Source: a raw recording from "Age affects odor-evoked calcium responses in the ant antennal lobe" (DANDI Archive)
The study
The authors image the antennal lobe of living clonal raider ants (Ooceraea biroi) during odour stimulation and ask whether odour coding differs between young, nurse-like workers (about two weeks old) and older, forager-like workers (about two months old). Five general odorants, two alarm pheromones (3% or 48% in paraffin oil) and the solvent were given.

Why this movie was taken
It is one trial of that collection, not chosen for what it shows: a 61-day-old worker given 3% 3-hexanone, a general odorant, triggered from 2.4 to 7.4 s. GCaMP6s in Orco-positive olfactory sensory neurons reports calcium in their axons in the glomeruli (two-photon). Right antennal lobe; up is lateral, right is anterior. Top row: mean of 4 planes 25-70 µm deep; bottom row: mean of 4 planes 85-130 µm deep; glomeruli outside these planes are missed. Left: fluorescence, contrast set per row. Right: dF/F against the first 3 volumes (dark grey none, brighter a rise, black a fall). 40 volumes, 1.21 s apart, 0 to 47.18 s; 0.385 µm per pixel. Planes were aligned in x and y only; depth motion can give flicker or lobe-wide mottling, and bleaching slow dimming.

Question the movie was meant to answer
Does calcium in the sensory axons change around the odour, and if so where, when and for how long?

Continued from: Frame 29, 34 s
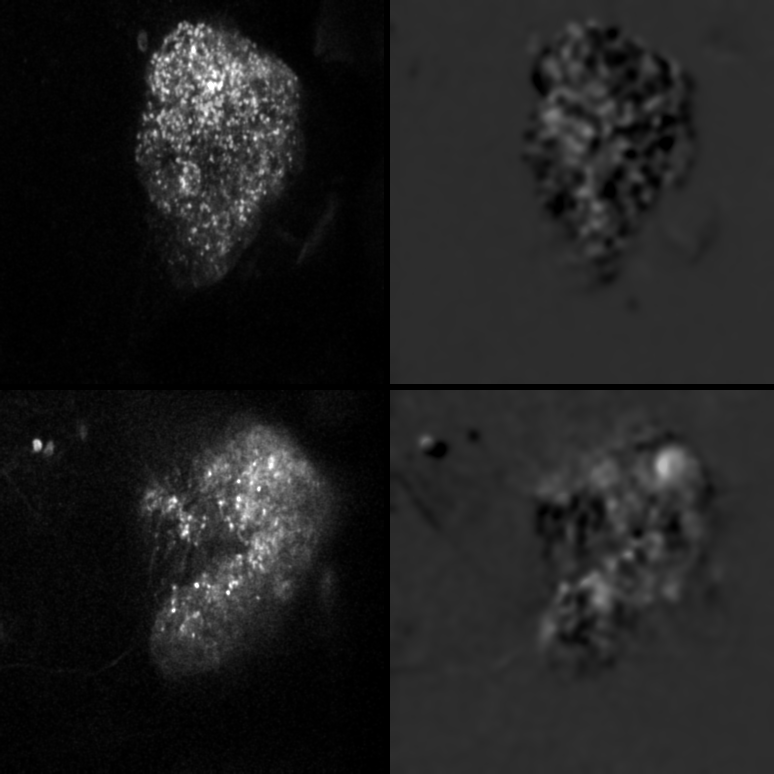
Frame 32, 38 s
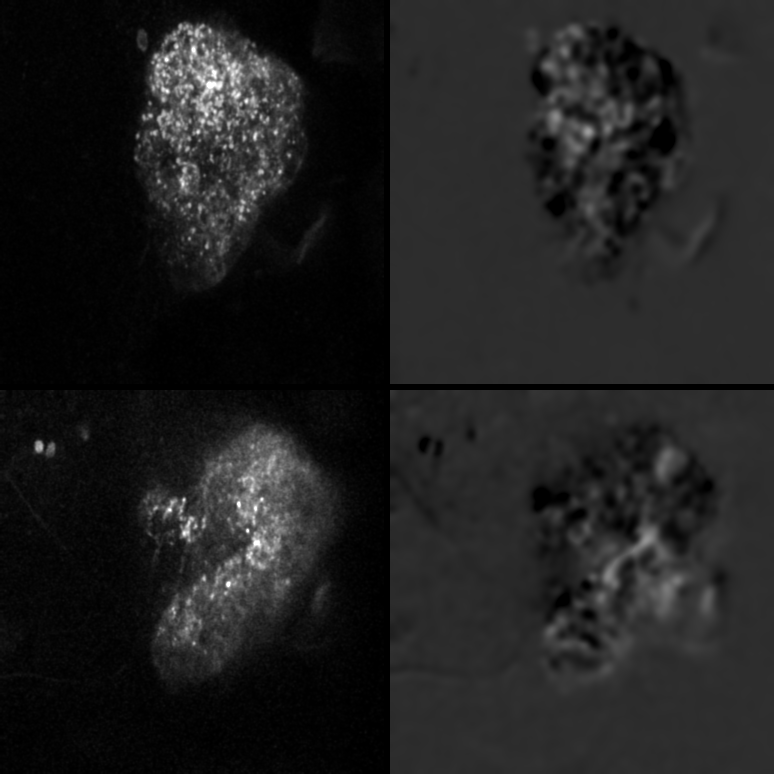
The receptor class feeding the lateral-anterior deep glomerulus is still active at 36 s, about 29 s after the odour valve closed. GCaMP6s there remains compact and only slightly weaker than at 34 s, at about 80% above baseline or half its peak. Its abrupt dimming to about 30% at 38 s is too sudden for calcium clearance and probably reflects terminals slipping partly out of the planes: in that same volume many bright varicosities vanish from the deep neuropil, the lateral part darkens broadly, and both small bodies outside the lobe turn dark.

The deep neuropil now looks much as it did in its displaced position during the pulse, which gives a useful comparison. At 6 s, in a similar position, the glomerulus was already about 100% above baseline, so its calcium must have fallen well since then.

The streak along the core returns with this shift, but at less than half its strength at 8 s. Displacement therefore explains its shape and part of its brightness, while the larger rise during and just after the pulse probably included evoked calcium. The banded posterior-medial pattern is probably displacement.

The anterior-medial patch swells at 35 s and 38 s whenever a body outside the anterior border brightens, so much of its rise now follows motion. The shallow axons show more displacement but no distinct new response.

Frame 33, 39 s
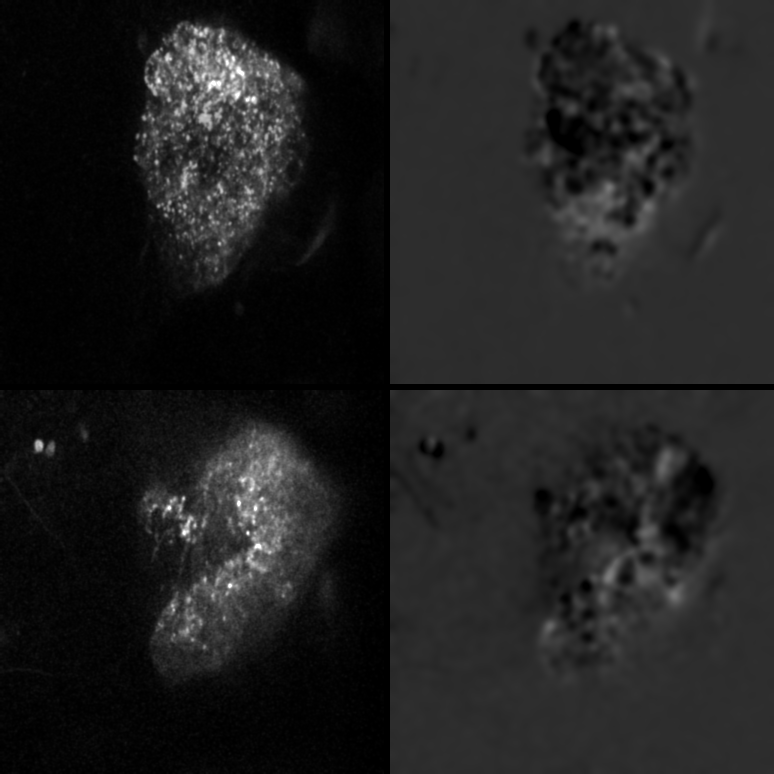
The receptor class feeding the lateral-anterior deep glomerulus probably still holds some raised calcium about 32 s after the odour valve closed, but far less than at its peak. GCaMP6s there remains a discrete rise of about 30%, though narrower than at 38 s, while the neuropil just anterior to it falls strongly. Because that fall appears within one volume, the terminals have probably shifted again, and this step alone says nothing about firing. The brain's position does: it is close to that of 10 s, when the same terminals were about 165% above baseline. Calcium has therefore largely subsided since then, even allowing for displacement.

The shallow lobe returns to much the same displaced state as at 5 s and 25 s: a deep posterior-central fall, a medial rise, a dim centre, and loss of the small body beside the posterior-lateral edge. This recurrence long after the odour weakens my suggestion at 5 s that the ant moved in reaction to it; spontaneous muscle or haemolymph movement is more likely.

In the deep planes, the core streak breaks up and the posterior-medial bands fade, both as displacement predicts. The broad anterior-medial patch shrinks to a spot at the lobe's edge.

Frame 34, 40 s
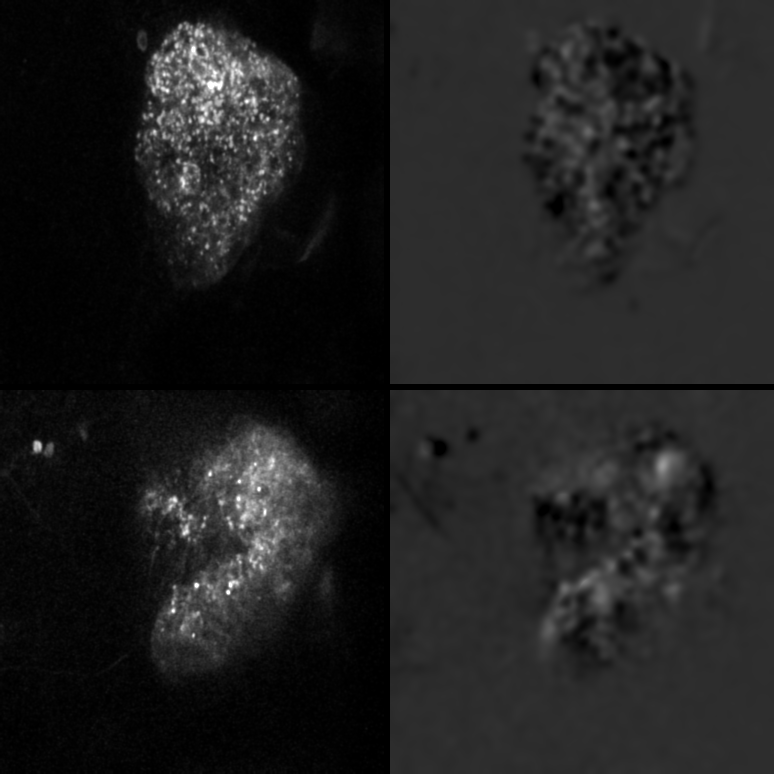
The receptor class feeding the lateral-anterior deep glomerulus still holds raised calcium about 33 s after the odour valve closed. GCaMP6s there is brighter and rounder again, and the strong fall just anterior to it shrinks to the lobe's edge. Recovery within one volume, without new odour, supports the view that the sudden weakening at 38 and 39 s came mainly from terminals slipping out of the planes. The recovery is incomplete, to about 55% above baseline against about 80% at 36 s and 165% at the peak, so firing has probably gone on waning beneath the shifts, unless the terminals remain partly out of focus.

The shallow lobe shows the return: its posterior-central fall and broad medial rise give way to fine mottling, and the small body beside the posterior-lateral edge reappears. Inhibition would not restore a structure outside the neuropil.

The deep planes have not fully settled. The posterior neuropil cluster darkens as its bright varicosities fade, while a granular rise spreads along the core's medial border, both probably displacement. The anterior-medial spot weakens further, so any response there has nearly ended or was displacement.

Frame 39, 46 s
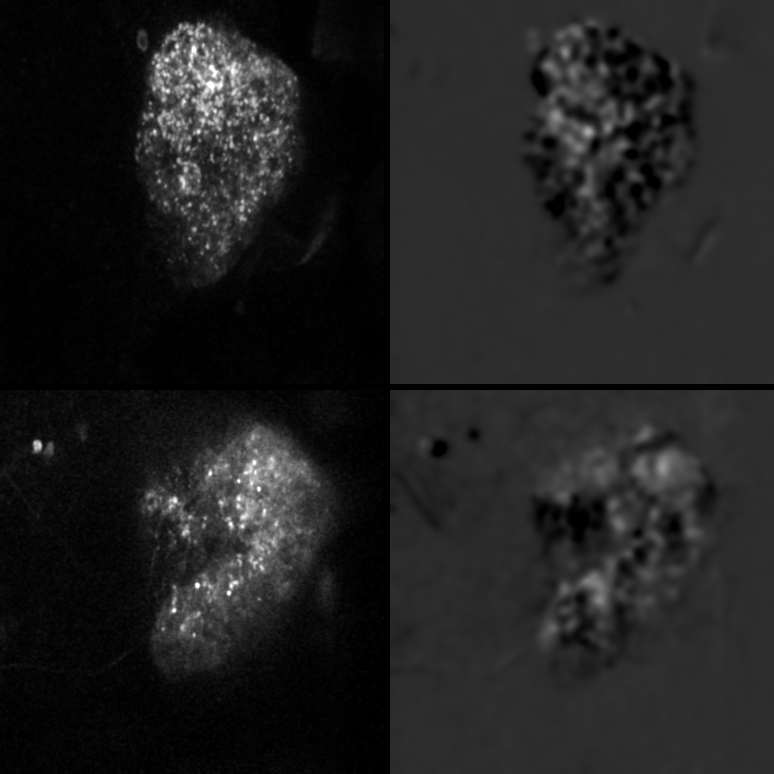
The receptor class feeding the lateral-anterior deep glomerulus has largely recovered more than 38 s after the odour valve closed, though GCaMP6s there has not returned to baseline. It holds a low plateau of about 55-60% from 41 s, roughly a third of its peak, and becomes broader and softer at 45 and 46 s, with a weaker shoulder on its posterior side. Weak residual firing could maintain this, from lingering odour or slow receptor-neuron shut-off. A lasting depth offset could equally supply part of it, because the raw fluorescence no longer shows the bright core that marked these terminals earlier. The spread is probably defocus or a lasting shift rather than late recruitment of a neighbour, because a paired rise and fall has also settled along the adjacent lateral edge.

The brain moves briefly at 41 and 45 s: each time a body outside the anterior border brightens and the nearby deep neuropil turns granular, then both fade within one volume. The deepening fall in the posterior neuropil cluster and the rise beside the core persist between these shifts, so slow drift probably underlies them, though inhibition in the cluster cannot be excluded. The shallow axons show coarser mottling but no focal response, and their medial patch has sunk close to baseline.

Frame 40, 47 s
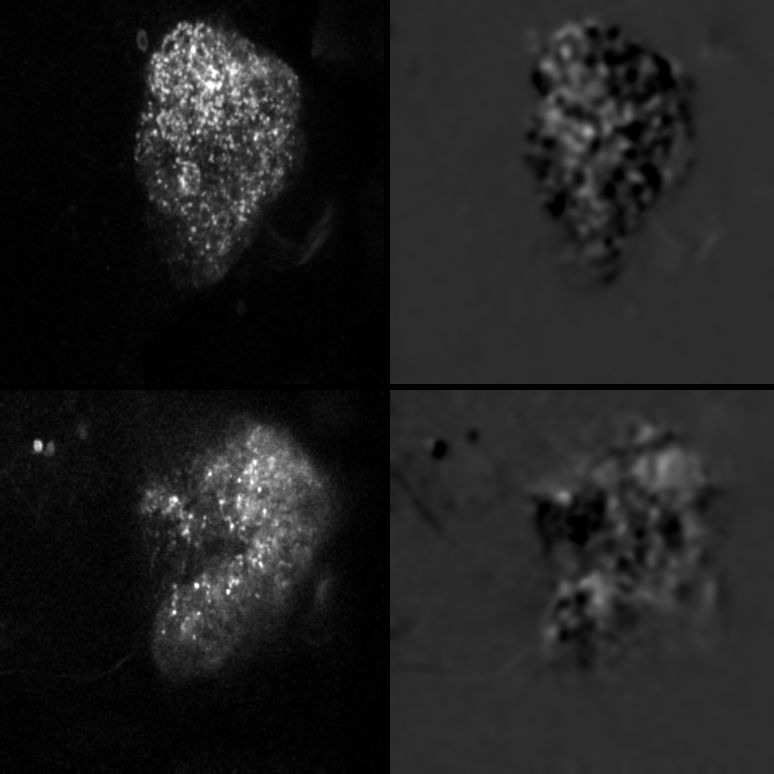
The receptor class feeding the lateral-anterior deep glomerulus ends the trial with its calcium mostly cleared, almost 40 s after the odour valve closed. GCaMP6s there is about 50% above baseline, under a third of its peak, and stays broad and soft with its posterior shoulder still present. The raw fluorescence shows diffuse neuropil there rather than the compact bright core seen at 10 s, so a lasting depth offset may supply part of this late signal, and the end of the response cannot be timed exactly.

The brain shifts slightly again as a body outside the anterior border brightens. The posterior neuropil cluster keeps its fall but gains a sharp rise on its lateral edge, a pairing that favours displacement over inhibition. The shallow axons barely change.

Overall, 3-hexanone clearly recruits one glomerulus in these planes, from about 5 to 6 s. Weaker recruitment beside the core is probable, because that rise grew and faded with the main one; in another trial with this odour in the same ant, the same glomerulus and a patch beside the core rose and decayed in much the same way. The shallow medial patch followed a similar course but remains less certain. This trial cannot link the slow decay to the ant's age.

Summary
In the ant antenna, odorants open receptor-Orco channels in sensory neurons, and spikes carry the signal to axon terminals, where calcium entry drives transmitter release. Axons sharing a receptor generally converge on one glomerulus. Before the odour, these terminals showed only motion-like mottling. At about 5 s, during the pulse, GCaMP6s began to rise in one lateral-anterior glomerulus of the deep planes, and by 6 s it was a compact patch about twice its baseline brightness. One receptor class was therefore probably recruited by 3-hexanone. Its calcium went on rising after the valve closed at 7.4 s, peaked at about 165% above baseline at 10-12 s, then decayed slowly: about 120% at 24 s, 80% at 36 s and 50% at the end. Sudden dips at 25 s and 38-39 s came with brain shifts and recovered only partly, so displacement was superimposed on a real decline. The brain shifted repeatedly, most clearly around 5, 25 and 39 s, accounting for most of the mottling.

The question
The movie answers much of it. Calcium clearly rises in the sensory axons of one lateral-anterior deep glomerulus, faintly at 5 s and convincingly at 6 s, about 3.6 s after the trigger. The 6 and 21 s frames show it best, because the patch keeps its place while the surrounding mottling changes. It falls to half its peak at some time between 25 and 36 s; the 38 and 47 s frames show why the end is uncertain, since tissue moves and the raw glomerulus loses its bright core. Weaker recruitment beside the core is probable: GCaMP6s there grew while the brain held still from 5 to 8 s, and later faded with the main response. A second 3-hexanone trial in the same ant reproduced the main glomerulus and a core-edge patch, while a trial with the alarm pheromone 4-methyl-3-heptanol did not excite the main glomerulus. A weak shallow medial rise, highest at 10-16 s, is possible. Unsampled glomeruli and the lack of a solvent trial here leave the full odour map and any age effect open.

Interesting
1. The response peaks 2-5 s after the pulse and outlasts it by about 29 s or more. Slow receptor-Orco shut-off, lingering odour or slow calcium clearance could explain this. In fly sensory neurons, strong odour pulses leave firing that continues for seconds, also from unresolved causes (PMC4994068). I am confident of the slow decay, which the second trial shared, but not of its cause. A photoionisation detector measuring odour, antennal recordings and a second odorant exciting the same glomerulus would separate these.

2. The glomerulus looks like a ring at 6 s and a bright core by about 10 s. Terminals near its rim could respond before inner ones, but the core saturates the display by then, and a small depth shift would look the same, so confidence is low. Faster imaging of this glomerulus in finely spaced planes, unsaturated and with a calcium-insensitive reference fluorophore, would test it.

3. The shallow lobe returns to a similar displaced state at 5, 25 and 39 s, suggesting recurring muscle contractions or haemolymph pumping. I am fairly sure of the movement, but not of its source or regularity. Simultaneous video of the body and recordings of muscle and heart activity, with and without odour, would show what drives it.

